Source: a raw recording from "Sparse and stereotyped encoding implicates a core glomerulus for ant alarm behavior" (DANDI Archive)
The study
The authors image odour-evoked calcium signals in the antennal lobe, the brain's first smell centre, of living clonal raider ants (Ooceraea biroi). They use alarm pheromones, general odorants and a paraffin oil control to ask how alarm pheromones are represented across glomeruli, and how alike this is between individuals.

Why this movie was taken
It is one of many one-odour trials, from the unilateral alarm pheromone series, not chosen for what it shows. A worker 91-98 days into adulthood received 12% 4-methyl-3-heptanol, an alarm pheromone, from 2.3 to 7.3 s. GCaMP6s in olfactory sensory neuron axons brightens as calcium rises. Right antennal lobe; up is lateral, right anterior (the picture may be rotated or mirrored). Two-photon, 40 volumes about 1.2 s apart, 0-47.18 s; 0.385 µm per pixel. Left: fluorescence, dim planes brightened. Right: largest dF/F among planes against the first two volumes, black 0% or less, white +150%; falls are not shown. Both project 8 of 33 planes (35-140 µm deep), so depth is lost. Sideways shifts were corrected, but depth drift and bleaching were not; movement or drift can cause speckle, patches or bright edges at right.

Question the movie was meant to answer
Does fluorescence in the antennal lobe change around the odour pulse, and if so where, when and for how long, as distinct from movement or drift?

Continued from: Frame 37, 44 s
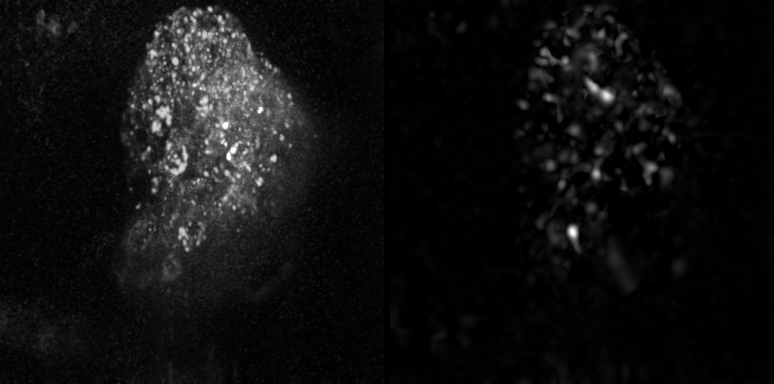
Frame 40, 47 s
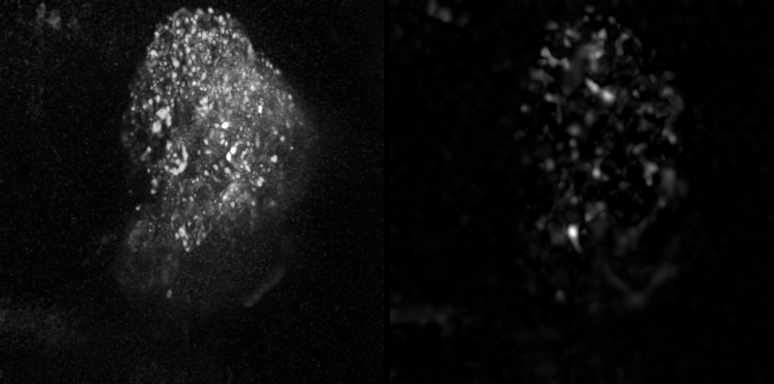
The antennal lobe ends the trial still shifting, with its few odour-timed sites largely faded. At 45 s the arrangement from 35 s recurs: the rod outside the lobe sharpens, the oblique band disappears, the upper-lobe patch dims and faint haze surrounds it. By 46 s that patch has recovered, and by 47 s V-shaped edges and an elongated patch beside the lower spot are back, much as at 31 s. Axon terminals could dim and refire this quickly, but repeating the same whole-tissue arrangement points to the brain revisiting a depth.

The candidate glomerulus shows at most faint fragments. The lower spot stays bright almost 40 s after odour without any rise and decay timed to the pulse. The patch near the lobe's edge has settled at about 30% dF/F, below its plateau near 45%, and the dim patch below the lobe is almost back to its level before 7 s.

This ant therefore probably did detect 4-methyl-3-heptanol, through a few sets of sensory axons rather than many. Weak or brief input could still be hidden by movement or lie in planes not shown; broad recruitment of glomeruli is not visible in those sampled here.

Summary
Olfactory sensory neurons carry smell signals from the antenna to the antennal lobe, where axons sharing a receptor generally converge on one glomerulus. GCaMP6s in these axons reports presynaptic calcium, so a response should brighten fixed groups of terminals and then decay. At 0 s the lobe rested with bright puncta and almost no dF/F signal. By 2 s the tissue had probably shifted in depth, because speckle spread while a rod outside the lobe nearly vanished. One glomerulus brightened as a ring at 2-4 and 7 s, then came and went without odour, notably at 12, 18, 25, 33, 38 and 42 s, often as structures outside the lobe rearranged. A different patch, about 7 by 5 µm near the lobe's edge, was dark until 6 s, rose at 7-8 s, held about 45% dF/F until near 25 s and fell to about 28% by 39-47 s. A spot at the upper tip and a broad, dim patch below the lobe rose at the same time and faded almost completely.

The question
Yes, probably, at a few sites. The edge patch is the strongest change that starts between 6 and 8 s. It cannot be explained by depth alone: when the arrangement of 2-4 s recurs at 18 s, the patch is about 50% dF/F instead of under 5%, and when the rod is sharp and the ring absent at 11 s it is again far brighter than at 6 s. In a repeat trial of this ant with the same odour, these three sites rose between about 6 and 9 s and decayed. The start, 4-5 s into the nominal pulse, is late, movement modulates the signal, and a paraffin oil trial was not compared, so this is likely rather than certain. The ring is mostly movement: it reaches similar strength at 7, 18 and 33 s. In the repeat trial a C-shaped patch beside or within the ring's position also rose late in the pulse, so a smaller odour response there is not excluded. The compact lower spot and upper-lobe speckle do not follow the pulse. No broad recruitment appears in the sampled planes, in keeping with the sparse responses to this pheromone in other workers (PMC11265976).

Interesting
The edge response outlasts a 5 s pulse by more than 20 s. Prolonged receptor firing, odour lingering on the antenna and slow calcium clearance could contribute. I am fairly confident of the long time course, but not of its cause. Varying pulse length, with antennal recordings, would test it. The edge site did not clearly rise in a trial of this ant with 3% 4-methyl-3-heptanone, although that trial moved a lot and used a lower concentration. An alcohol-selective glomerulus, PGa, is known in this species (PMC11265976); whether this is the same one is a guess that anatomical matching could settle.

The lobe revisits a few arrangements, with the ring returning about every 4 to 6 s until 42 s. Muscle contraction or haemolymph pumping could move the brain, though slow sampling may disguise a faster rhythm. I am fairly confident of movement, but not of its cause. Faster imaging with a calcium-insensitive marker and a record of muscle or heart activity would test this.

Bright puncta fill the resting lobe of this 91-98-day-old worker. They could be axonal swellings, indicator aggregates or autofluorescent age pigment. I am confident they exist, but unsure what they are. Comparing young and old ants, with and without GCaMP6s, alongside synaptic and lysosomal staining, could separate these.

